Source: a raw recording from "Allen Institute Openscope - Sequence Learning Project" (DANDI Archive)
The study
Head-fixed mice on a running wheel passively watch three 2 s natural movie clips (A, B, C) while two-photon microscopy images four visual cortical areas at two depths each. It asks whether cortical neurons come to predict a learned sequence, and whether several areas do so.

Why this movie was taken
It is one of many recordings from the project, not chosen for what it shows, and may be uneventful. Awake mouse 677038 (female, 113 days, Cux2-CreERT2;Camk2a-tTA;Ai93) is 52 min into a training session, in the random-order part after 500 A-B-C repeats. Posteromedial visual cortex (PM), 267 µm deep. GCaMP6f in upper-layer excitatory neurons brightens when a cell fires. Left: fluorescence; right: the same field as dF/F against each pixel's median in the clip, 0% black to +34% white. Flickering speckle is noise. 142 frames, 0-59.26 s, about 0.42 s apart, each averaging 4 raw frames; motion-corrected, smoothed; 1.17 µm per pixel. Running speed is 0 throughout. Stimuli last 2 s each, back to back. Onsets (s): A 0.8, 12.8, 18.8, 32.8, 38.8, 42.8, 52.8; B 2.8, 6.8, 30.8, 36.8, 44.8, 46.8, 48.8, 50.8, 54.8; C -1.2, 4.8, 8.8, 10.8, 16.8, 20.8, 22.8, 26.8, 34.8, 40.8, 56.8; grey 14.8, 24.8, 28.8, 58.8.

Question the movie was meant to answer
Does fluorescence change in any cells during the clip, where and when, and is any change related to the clips or grey screen?

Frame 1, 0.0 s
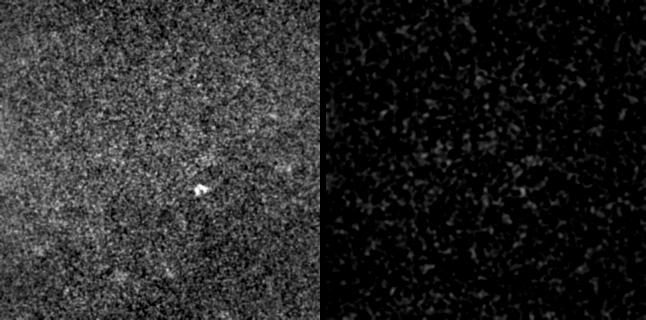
The tissue is the superficial cortex of PM, a higher visual area that receives input from primary visual cortex. Its upper-layer excitatory neurons sit among inhibitory cells, glia and vessels that carry no label here. When one of these neurons spikes, voltage-gated channels admit calcium, which binds GCaMP6f. Fluorescence rises within roughly a hundred milliseconds and fades over about a second, so each frame should catch a burst of firing, though single spikes may be lost in the noise. In mouse visual cortex, firing to natural movies is typically sparse and varies between repeats. After 500 A-B-C repeats, the random order tests whether cells follow the clip itself, its expected position or neither; running cannot explain changes, because the mouse is still.

Clip C has been on for 1.2 s, and the population looks quiet. One compact, irregular body near the middle of the field far outshines a few faint, possibly somatic spots. Its dF/F is barely above the speckle, so it is near its own median: probably a neuron with high resting calcium or strong indicator expression, although autofluorescent material is possible. No other cell-sized patch stands out, which does not rule out weak firing.

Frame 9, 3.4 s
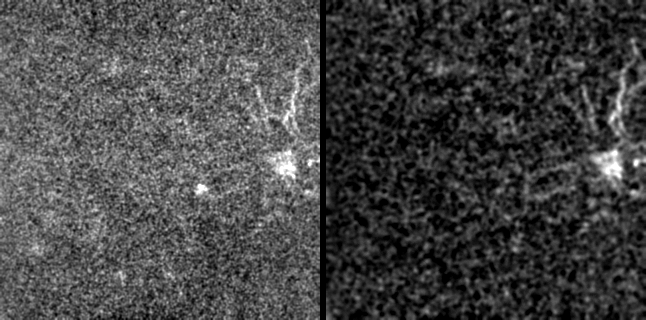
One neuron near the field's edge probably fires a strong burst between 2.9 and 3.4 s, after a nearly quiet clip A: only a faint, diffuse patch near another edge rose at 0.4-0.8 s, around A's onset, and it was gone by 1.3 s. The neuron's soma, only a faint spot before, now shines along with branching processes on one side and fainter ones on the other. That pattern suggests that spikes propagated back into the dendrites and opened calcium channels there, though the in-plane branches cannot all be traced to this soma. Small bright bodies beside it may be dendrite segments or a second cell.

The whole field also brightens, by about the same amount in dark and bright tissue. Calcium in labelled neuropil should add most where there is most label, so stray light from the screen is likelier. It cannot explain the soma and branches, which rise far above it. A brief depth shift could still contribute to those, so the next frames matter: a calcium signal should decay gradually.

Clip B began at 2.8 s, and C, A, B happen to follow the trained order here. The timing fits a response to B, its expected arrival, or spontaneous firing. The brightest central body stays lit, apparently uninvolved.

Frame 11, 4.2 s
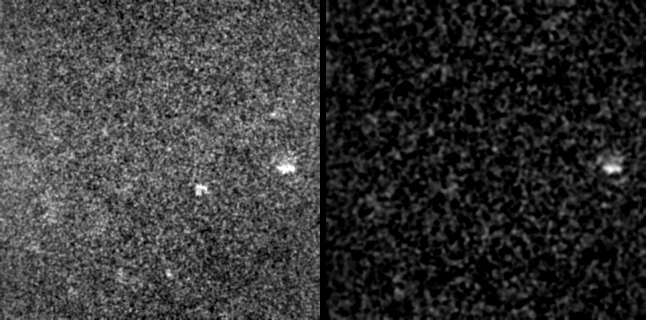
The neuron is clearing the calcium from its burst, and the order of fading supports firing over a depth shift as the main cause. Its dendrites drop to about half by 3.8 s, with one branch still traceable, and to baseline by 4.2 s. The core of the soma brightens slightly further at 3.8 s and at 4.2 s still holds about four-fifths of its peak. Thin dendrites have more membrane per volume, so pumps and exchangers usually clear calcium from them faster than from a cell body. Continued weak spiking could also have held the soma up at 3.8 s.

The outer parts of the soma have dimmed more than its core, which leaves a compact remnant on one side. That may be calcium lingering there, though a small change in focal depth could reshape it and hasten the branches' disappearance.

The field-wide rise is shrinking but has not gone, and no other neuron clearly joins in. The signal falls while clip B is still playing, so any response was brief; one event cannot link it to B.

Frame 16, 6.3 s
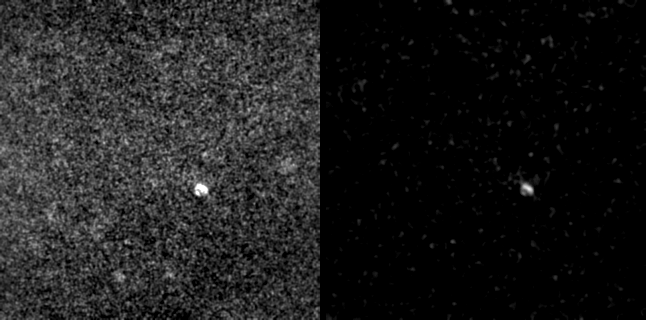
The central body has probably fired: between 5.9 and 6.3 s its signal jumps and it looks fuller and rounder. The field around it is darker than at 4.2 s, so a general brightening cannot explain the jump. This favours a live neuron over autofluorescent material, though a depth shift could still reshape it. One frame cannot yet show a calcium decay.

The edge neuron has finished clearing its calcium, fading from 4.6 s to no distinct dF/F by 5.9 s, as expected if spiking stopped. Another cell, near the opposite edge, gives a weaker, shorter rise, faint at 4.6 s, clearest at 5.0 s and nearly gone by 5.5 s. Its first hint precedes clip C at 4.8 s, so C may not have started it.

The central rise comes 1.1-1.5 s into C, yet that body was near baseline 1.2 s into the previous C. The field brightens again early in C, at 5.0-5.5 s, and darkens by 6.3 s, as it did late in B, so stray light probably follows the changing luminance of the clips.

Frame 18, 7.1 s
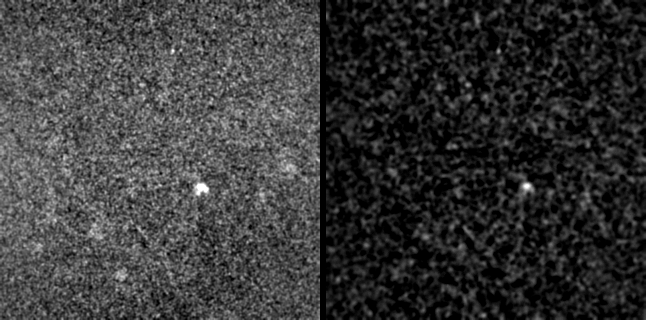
The central neuron's calcium builds further and then starts to fall. Its signal above the surrounding tissue is strongest at 6.7 s, while the field stays dark, so several spikes probably added up over 0.4-0.8 s. A faint thin streak leaves the soma in the same direction at 6.3 and 6.7 s and cannot be followed at 7.1 s; it may be a dendrite that loaded with the soma. The rise began and reached its brightest frame during clip C, before B started at 6.8 s, so B did not trigger it. The early part of C, or spontaneous firing, remains possible.

At 7.1 s the soma's signal has fallen to about half of its peak although the field has brightened, which fits calcium clearance beginning. The tissue stays within a fraction of a micrometre of its usual position, so sideways movement does not explain the fall, although a small depth change cannot be excluded. The field's rise as B begins is equal in dark and bright tissue, so it is probably screen light and not a population response to B. No other soma clearly fires.

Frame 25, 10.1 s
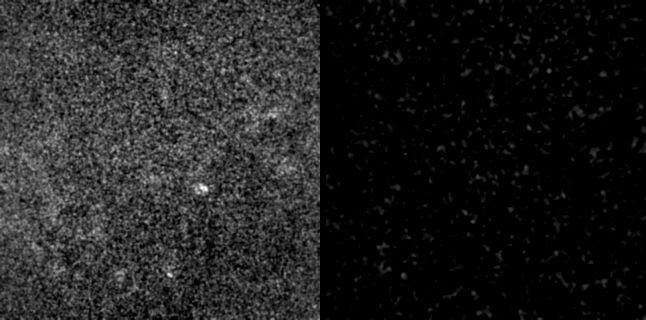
The central neuron's calcium signal decays over about a second. Its excess over the surrounding tissue halves between 6.7 and 7.1 s, halves again by 7.6 s, and is near its earlier level by 8.0 s. A smooth fall of this kind, while the field brightens and then dims, fits pumps and buffers clearing calcium after a short burst better than a depth shift. During the next C, which starts at 8.8 s, the neuron shows no rise up to 10.1 s, although it brightened 1.1-1.5 s into the previous one. This weakens a reliable link to C, as sparse, variable firing would predict.

A different cell near one corner probably fires weakly late in B: faint at 8.0 s, clearer at 8.4 s while the field darkens, and gone by 9.2 s. A second spot below it rises weakly at the same time, near the limit of detection.

By 10.1 s the whole field has dimmed, 1.3 s into C, as it did late in the previous C. With no cellular pattern and the same timing in the clip, fading screen light is likelier than quieter neuropil.

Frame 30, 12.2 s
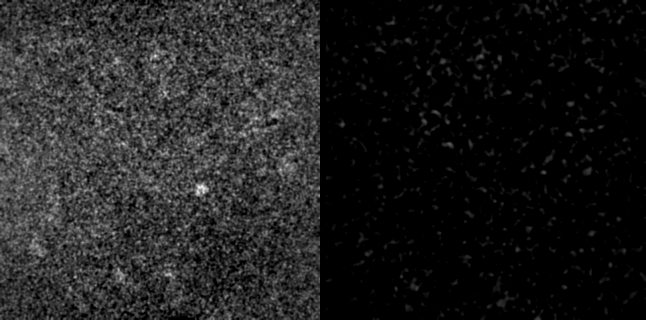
A neuron near one edge of the field, well away from the central neuron, probably fires a brief burst 0.1-0.5 s into the C that began at 10.8 s. At 10.9 s it is lost in the speckle; by 11.3 s it has a bright, compact core with a fainter halo, perhaps soma and nearby dendrite. Only a weak patch remains at 11.8 s, and none is clear at 12.2 s. That quick loss fits a small calcium load being cleared, but a shift in depth could have sharpened the peak. A faint spot at the same place at 10.5 s, before C, may be noise or earlier weak firing, so C is not established as the trigger.

The whole field also brightens from 10.9 s, peaks at 11.3 s and fades by 12.2 s. It does so equally in dark and bright tissue and at about the same times in the clip as in the previous two Cs, so screen light probably accounts for it. The neuron rises far above this background.

The central neuron stays near its median again 1.1-1.4 s into C, further weakening its link to that clip.

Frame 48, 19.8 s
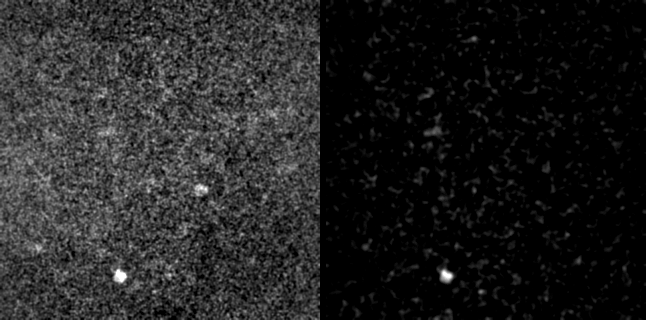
Several neurons now take turns firing, in different places and under different stimuli, as expected of sparse coding. The edge cell active at 5.0 s fires again at 12.6-13.0 s, from late in C into the first 0.2 s of A, and another soma brightens with it. Two cells, one cut by the field's edge, light up together by 15.1 s, 0.3 s into grey, after no clear signal at 14.7 s. They stay active through most of the grey and largely fade by 17.2-17.7 s, so a clip is not needed for firing here, though a delayed response to A's end is possible.

Another soma, beside the central neuron, fires from 17.7 s, 0.9 s into C, peaks at 18.1 s and has mostly cleared by 18.9 s. The lower cell gives brief transients at 13.4 s, 0.6 s into A, and at 17.2 s, 0.4 s into C, then a strong one that builds over 19.3-19.8 s, 0.5-1.0 s into A. Two of three As so far were followed by a rise at similar delays, but C was too, so tuning to A is only a hypothesis.

The field dims during A and late in C but is nearly flat in grey, as stray light from the screen would be. The central neuron stays near its median.

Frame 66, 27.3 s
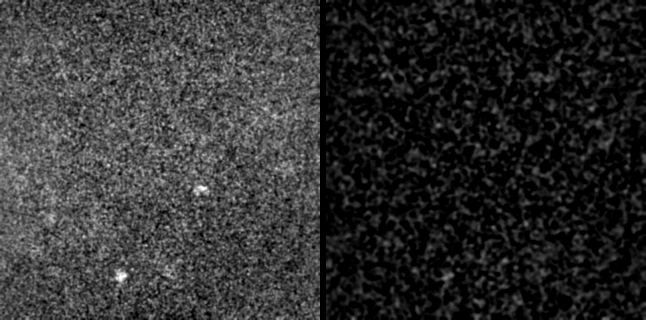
The lower neuron fires repeatedly, and its activity follows no single stimulus. Its calcium from the burst during A falls steadily to near its quiet level by 21.9 s. By 22.3 s, 1.5 s into C, its soma jumps to its brightest, and at 22.3-22.7 s a thin process, probably a dendrite, lights up beside it, suggesting a burst strong enough to load the dendrite. The soma stays high until 24.4 s, late in the next C, so it probably keeps spiking. It dips by 25.2 s, rises modestly again at 25.6-26.1 s, 0.8-1.3 s into grey, and then declines. At 27.3 s it still stands about twice as far above its surroundings as in the first 12 s, although its dF/F is small: frequent firing has raised its median.

Other cells take turns. The corner cell of 8.4 s fires from 21.9 s, peaks at 22.7 s and fades by 24.8 s. The cell below it appears at 23.5 s, is clearest at 25.2 s, 0.4 s into grey, and is gone by 26.5 s. The soma beside the central neuron rises weakly at 21.9 s, 1.1 s into C, close to the delay of its earlier burst.

The field's brightness rises and falls without matching these cells. The central neuron shows no clear rise.

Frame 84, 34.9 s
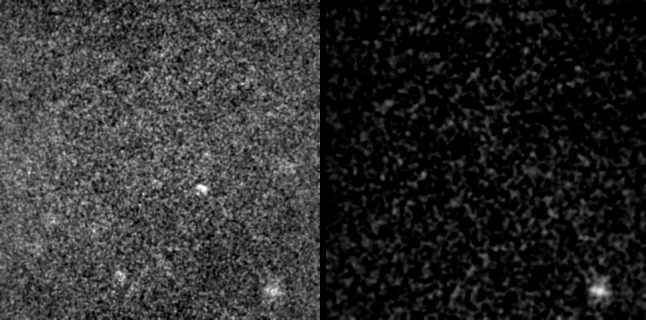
The population is mostly quiet from late C through grey, then two neurons fire in turn. The lower neuron rises slightly at 29.0 s, just after grey begins, and is back at its quiet level by 30.3 s. It then gives a strong signal at 31.1 s, 0.3 s into B, far above a modest field-wide rise, and the calcium clears over the following second. The timing fits a response to B or to the end of grey, but a small increase at 30.7 s hints that firing began just before B, and this cell was not seen to rise in the two earlier Bs. It stays modestly raised in the next A without a clear burst.

A second neuron, near a corner, starts to fire during that A: faint at 33.6 s, it is bright by 34.0 s, 1.2 s into the clip, and stays so to 34.9 s, with a compact core and a diffuse halo that may be proximal dendrites or out-of-focus soma. C, on for only about 0.1 s by then, did not start it. A weak patch near another edge appears in one frame at 31.5 s and is too brief to call. The central neuron shows no clear rise.

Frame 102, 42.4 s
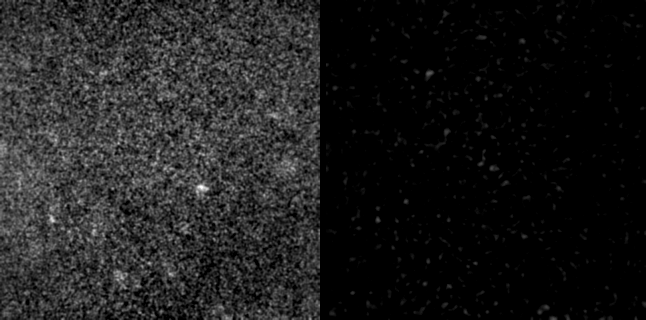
Four neurons fire one after another, and the population then falls quiet. The corner neuron has largely cleared its calcium by 35.7 s while C is still playing, which fits a burst that began in A. A small soma near the bottom edge is active at 35.7-36.1 s, 0.9-1.3 s into C, faint at 36.6 s and lost by 37.4 s; a weak patch at the same place had risen at 0.8 s.

The lower neuron then jumps from quiet at 36.6 s to one of its strongest signals at 37.0 s, only 0.2 s into B, and decays over about a second while B plays. It has now fired early in two successive Bs, so a response to B gains some support, but so short a delay leaves little time for vision and indicator, it stayed quiet in the two earlier Bs, and it also fired in A, C and grey. Neither recent B followed A, so the trained transition is not required.

A diffuse edge cell, probably partly out of focus, lights up by 39.1 s, 0.3 s into A, is strongest at 39.5 s and is gone by 41.2 s. A onset is a possible trigger, but one event cannot show it. No soma stands out during the next C.

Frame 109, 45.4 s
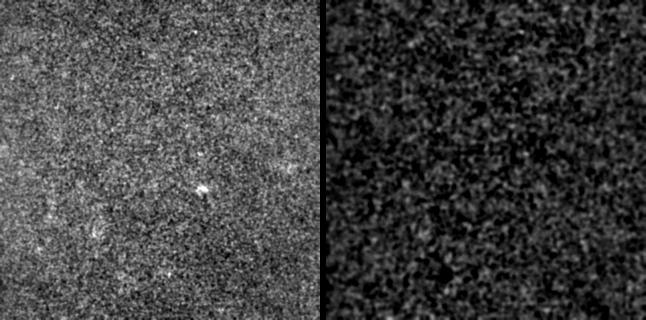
The lower neuron fires again around the start of A, then falls quiet as B begins. Its soma is faint at 42.4 s, already brighter at 42.9 s and strongest at 43.3 s, 0.5 s into A, while the field darkens. It fades unevenly through 45.0 s, as calcium is probably cleared. A rise this close to A's onset at 42.8 s leaves little time for a visual response, so firing may have begun earlier. Still, this is the third of six As with a rise in its first second, after those at 12.8 and 18.8 s.

At 45.4 s, 0.6 s into B, this soma is a dark spot in dF/F because the field has brightened while the cell is back at its quiet level, below a median raised by frequent firing. It therefore did not repeat its last two early-B responses, despite A-B matching the trained order.

A neuron near an upper corner brightens 1.8 s into A and is lost by 45.0 s, a brief burst or a depth shift. The field-wide rise has no cellular pattern and repeats the time course of earlier Bs, so it is probably screen light.

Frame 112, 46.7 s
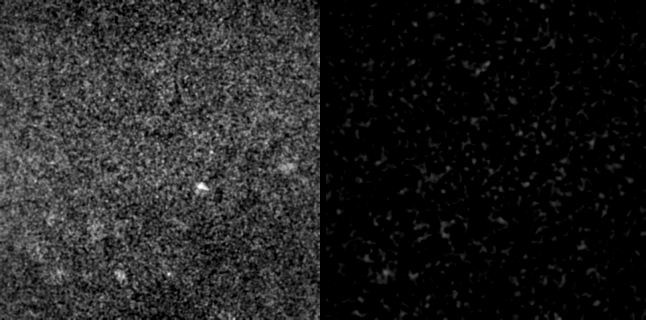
The population is quiet through the rest of B, with no soma producing a clear calcium transient. The lower neuron remains a compact spot from 45.8 to 46.7 s, mostly at the quiet level it had in the first 12 s, so a late response to B is not supported. The tissue moves by less than a micrometre, so its dark look at 45.4 s reflects low calcium against a raised median and a brighter field, and its silence early in this B stands.

By 46.7 s fluorescence has dropped across the whole field, just before the next B begins. All three earlier Bs that began before 40 s also dimmed toward their end, so the loss fits the clip's own luminance reaching the detector better than reduced neuropil activity. A faint patch near the lower corner stands slightly above this darker background, perhaps a weakly active cell, but one frame is not enough to call it. The central body stays bright without a dF/F rise.

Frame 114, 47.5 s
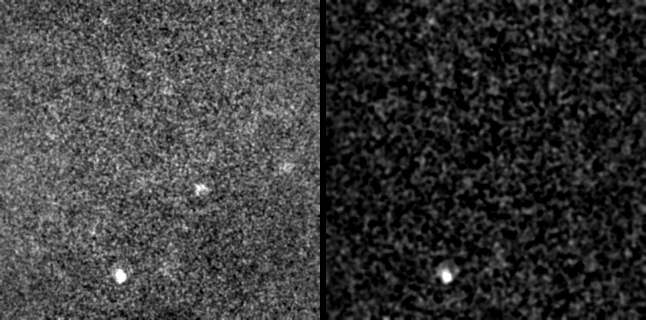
The lower neuron fires a strong burst as B restarts. Its soma is near its median at 46.7 s, just before onset, and among its brightest by 47.1 s, 0.3 s into the clip. By 47.5 s the bright core is smaller, with a fainter halo on one side, although the field has brightened. That suggests calcium clearance has begun, but a small depth change could also reshape it.

The cell has now fired early in three of the last four Bs, which strengthens a link to B's onset. Those three followed grey, C and B, so the trained A-B transition is not needed. Both A-B pairs so far gave no clear rise, but so did B after C at 6.8 s, and its firing in other stimuli still leaves coincidence possible.

A small body near the upper edge brightens at 47.1 s and is nearly gone by 47.5 s, perhaps a brief burst in a small or partly out-of-focus cell. The faint corner patch does not develop, so it was probably noise. The central neuron shows no dF/F rise.

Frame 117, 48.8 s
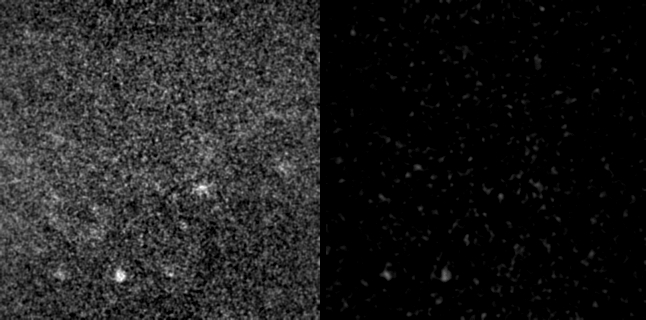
The lower neuron's burst declines while B is still playing. Its dF/F falls from strong at 47.5 s to weak at 47.9 s and close to background by 48.3 s. The field is about as bright at 47.9 s as at 47.5 s, so a general dimming cannot explain the first drop. Pumps and buffers clearing a brief calcium load probably can. Clearance is not complete: at 48.3 s the soma still stands about twice as far above its surroundings as when the cell is quiet, and only its raised median makes dF/F look flat.

By 48.8 s the whole field has dimmed, as it does at the end of each B, yet this soma is modestly brighter than at 48.3 s even against its own surroundings. A smaller body toward the nearby corner also stands out, at the same place as the faint patch of 46.7 s, so that patch was probably a weakly active cell and not noise. Both may be starting to fire weakly. B is only just restarting, too soon for a visual response to this repeat. The central neuron shows no dF/F rise.

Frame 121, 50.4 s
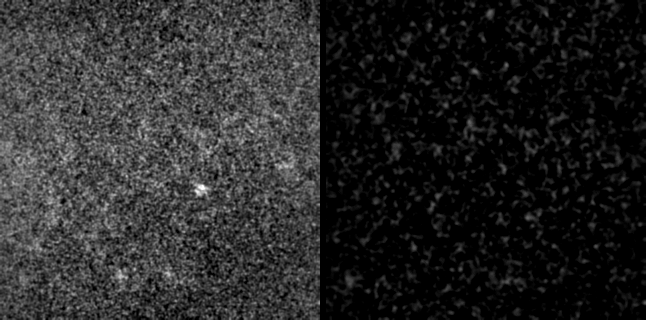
The lower neuron fires weakly at most in this B. Its soma stays bright at 49.2 s, but the rise was already present as B restarted, and at 0.4 s into the clip, when its last burst was near peak, its dF/F is only modest. It is close to background by 49.6 s and faint by 50.4 s. Early firing now holds for three of the last five Bs, so any B response is unreliable. Adaptation to repeated B is a guess that the strong second B does not readily support.

A diffuse body closer to the corner stays slightly above background from 49.6 to 50.4 s, perhaps a weakly active, out-of-focus cell; the small body seen at 48.8 s lies elsewhere and has faded. Another soma, near the bottom edge, rises weakly at 49.2 s.

The field brightens to 49.6 s, 0.8 s into B, then dims without recruiting clear somata, the same course as in earlier Bs, so it most likely tracks the light of the clip. The central neuron shows no clear rise.

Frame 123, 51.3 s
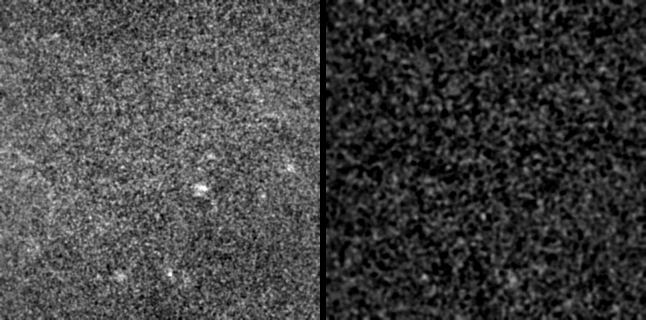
A neuron near the bottom edge of the field, apparently separate from the lower neuron, probably fires a brief burst around B's restart at 50.8 s. It rose weakly at 49.2 s, is indistinct at 50.4 s and stands well above a darker field at 50.9 s. Only 0.1 s into B, that leaves little time for visual delay plus indicator rise, so firing probably began late in the previous B or spontaneously. The signal is a partial ring, brightest on one side, as expected when GCaMP fills cytoplasm around an unlabelled nucleus.

By 51.3 s only a weak remnant stands out, although the field has brightened. The tissue has not shifted sideways, so calcium clearance is the likelier reason. The field's rise repeats that of earlier Bs and gives no ground for inferring a population response.

The lower neuron shows no clear rise 0.5 s into B, leaving early firing in three of the last six Bs. The corner body is already lost at 50.9 s, and the central neuron shows no rise.

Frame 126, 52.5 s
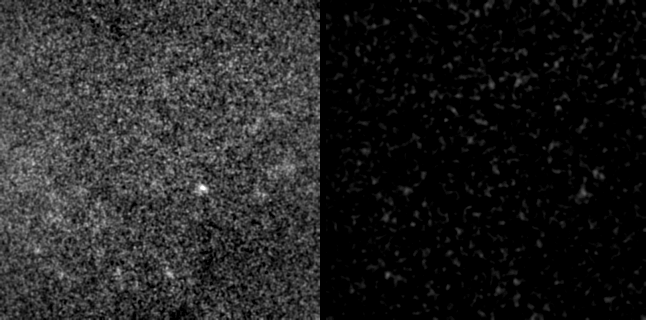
The imaged neurons stay mostly quiet through the rest of this B. The bottom-edge cell finishes clearing its calcium: a diffuse remnant is just visible at 51.7 s and gone by 52.1 s. The lower neuron shows no late rise. A small patch near one edge stands slightly above the dark field at 52.5 s, too weak and brief to call firing.

The whole field, however, is brightest around 51.3-51.7 s, 0.5-0.9 s into B, then drops sharply by 52.5 s, before A begins. In all eight Bs so far it has peaked 0.6-0.9 s in and dimmed toward the end; A and C have their own repeatable courses, and grey is nearly flat. The brightness is therefore locked to the clips. It changes by about the same amount in dark tissue and in bright cell bodies, whereas calcium in labelled neuropil should scale with the label, so light from the screen reaching the detector is the best explanation. A small neuropil response beneath it cannot be excluded. The central neuron stays bright in fluorescence without a dF/F rise.

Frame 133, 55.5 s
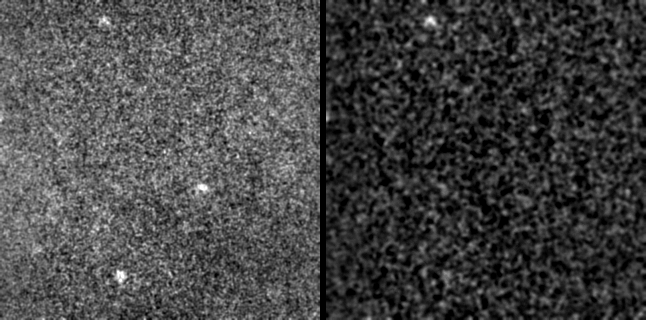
The lower neuron fires one of its strongest bursts during A. Its soma is faint 0.2 s into the clip, clear at 53.4 s and brightest at 53.8 s in a dark field, so spikes probably summed before calcium clearance dimmed it by 54.6 s. The peak comes 1.0 s into A, as at 19.8 s, and smaller rises came 0.5-0.6 s into A at 13.4 and 43.3 s. Four of seven As have thus been followed by firing within a second, at least as good a case as B's three of the eight before this one, but three As gave no clear burst and the cell also fires in C and grey.

It holds its level at 55.1 s, 0.3 s into B, instead of decaying, perhaps because of a few new spikes, but this is not a clear early-B burst. At 55.5 s its soma still glows well above its 52.5 s level despite little dF/F, because its median is raised by frequent firing.

A neuron near the upper edge appears by 55.1 s and persists at 55.5 s; it is at the place of the cell that fired early in B at 47.1 s and through grey at 15.1-16.8 s, so it is not specific to B. The field again follows the clips, brightening at A's onset and early in B, as screen light would.

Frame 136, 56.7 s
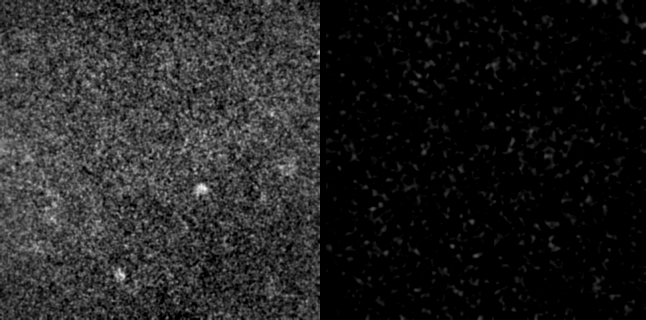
The neuron near the upper edge ends its brief burst. Its soma, bright at 55.5 s, is only a small remnant by 55.9 s and a faint patch at 56.3 s, and it is gone by 56.7 s, so calcium is probably being cleared while B still plays. Two diffuse patches near the lower neuron appear only at 55.9 s. They could be weakly active, out-of-focus cells, but so short a visit fits a depth shift as well.

The lower neuron fires no clear new burst. Its soma is back at its quiet level by 55.9-56.3 s and slightly brighter at 56.7 s without a dF/F rise, a change too small to separate weak firing from noise.

The whole field falls from 55.9 s to deep darkness at 56.7 s, 1.9 s into B and just before C, so C did not cause it. This repeats the late-B darkening, by nearly equal amounts in dark and bright tissue, and fits the luminance of the clip reaching the detector better than quieter neuropil. The central neuron shows no dF/F rise.

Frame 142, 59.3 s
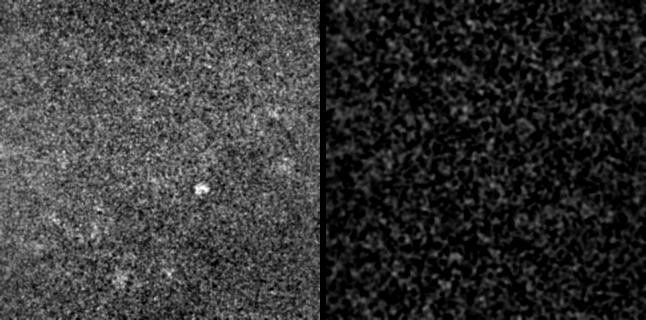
A neuron near the edge of the field fires what is probably a strong burst early in the last C. Its soma is indistinct at 56.7 s, among the brightest bodies at 57.2 s, 0.4 s into the clip, and only faintly above the background by 57.6 s, while the field stays bright. A small remnant lingers to 58.4 s, which fits calcium clearance after a short burst; the tissue moves by less than a micrometre, too little to create the peak. It is the cell that fired weakly at 5.0 s, 0.2 s into C, and at 12.6-13.0 s, across the end of a C. The timing allows a response to C, but the other Cs gave no clear burst, and the 5.0 s event was hinted at before C began.

A diffuse patch, perhaps an out-of-focus cell, appears only at 58.8 s, too close to grey's onset to be a response to it. The lower and central neurons show no clear dF/F rise.

The whole field brightens at 57.2-57.6 s, darkens by 58.0-58.4 s and returns to its steady grey level after about 58.8 s, as in earlier Cs and greys. Each clip thus carries its own brightness course, which screen light explains best. The cells themselves show sparse, brief firing, with none reliably tied to one stimulus.

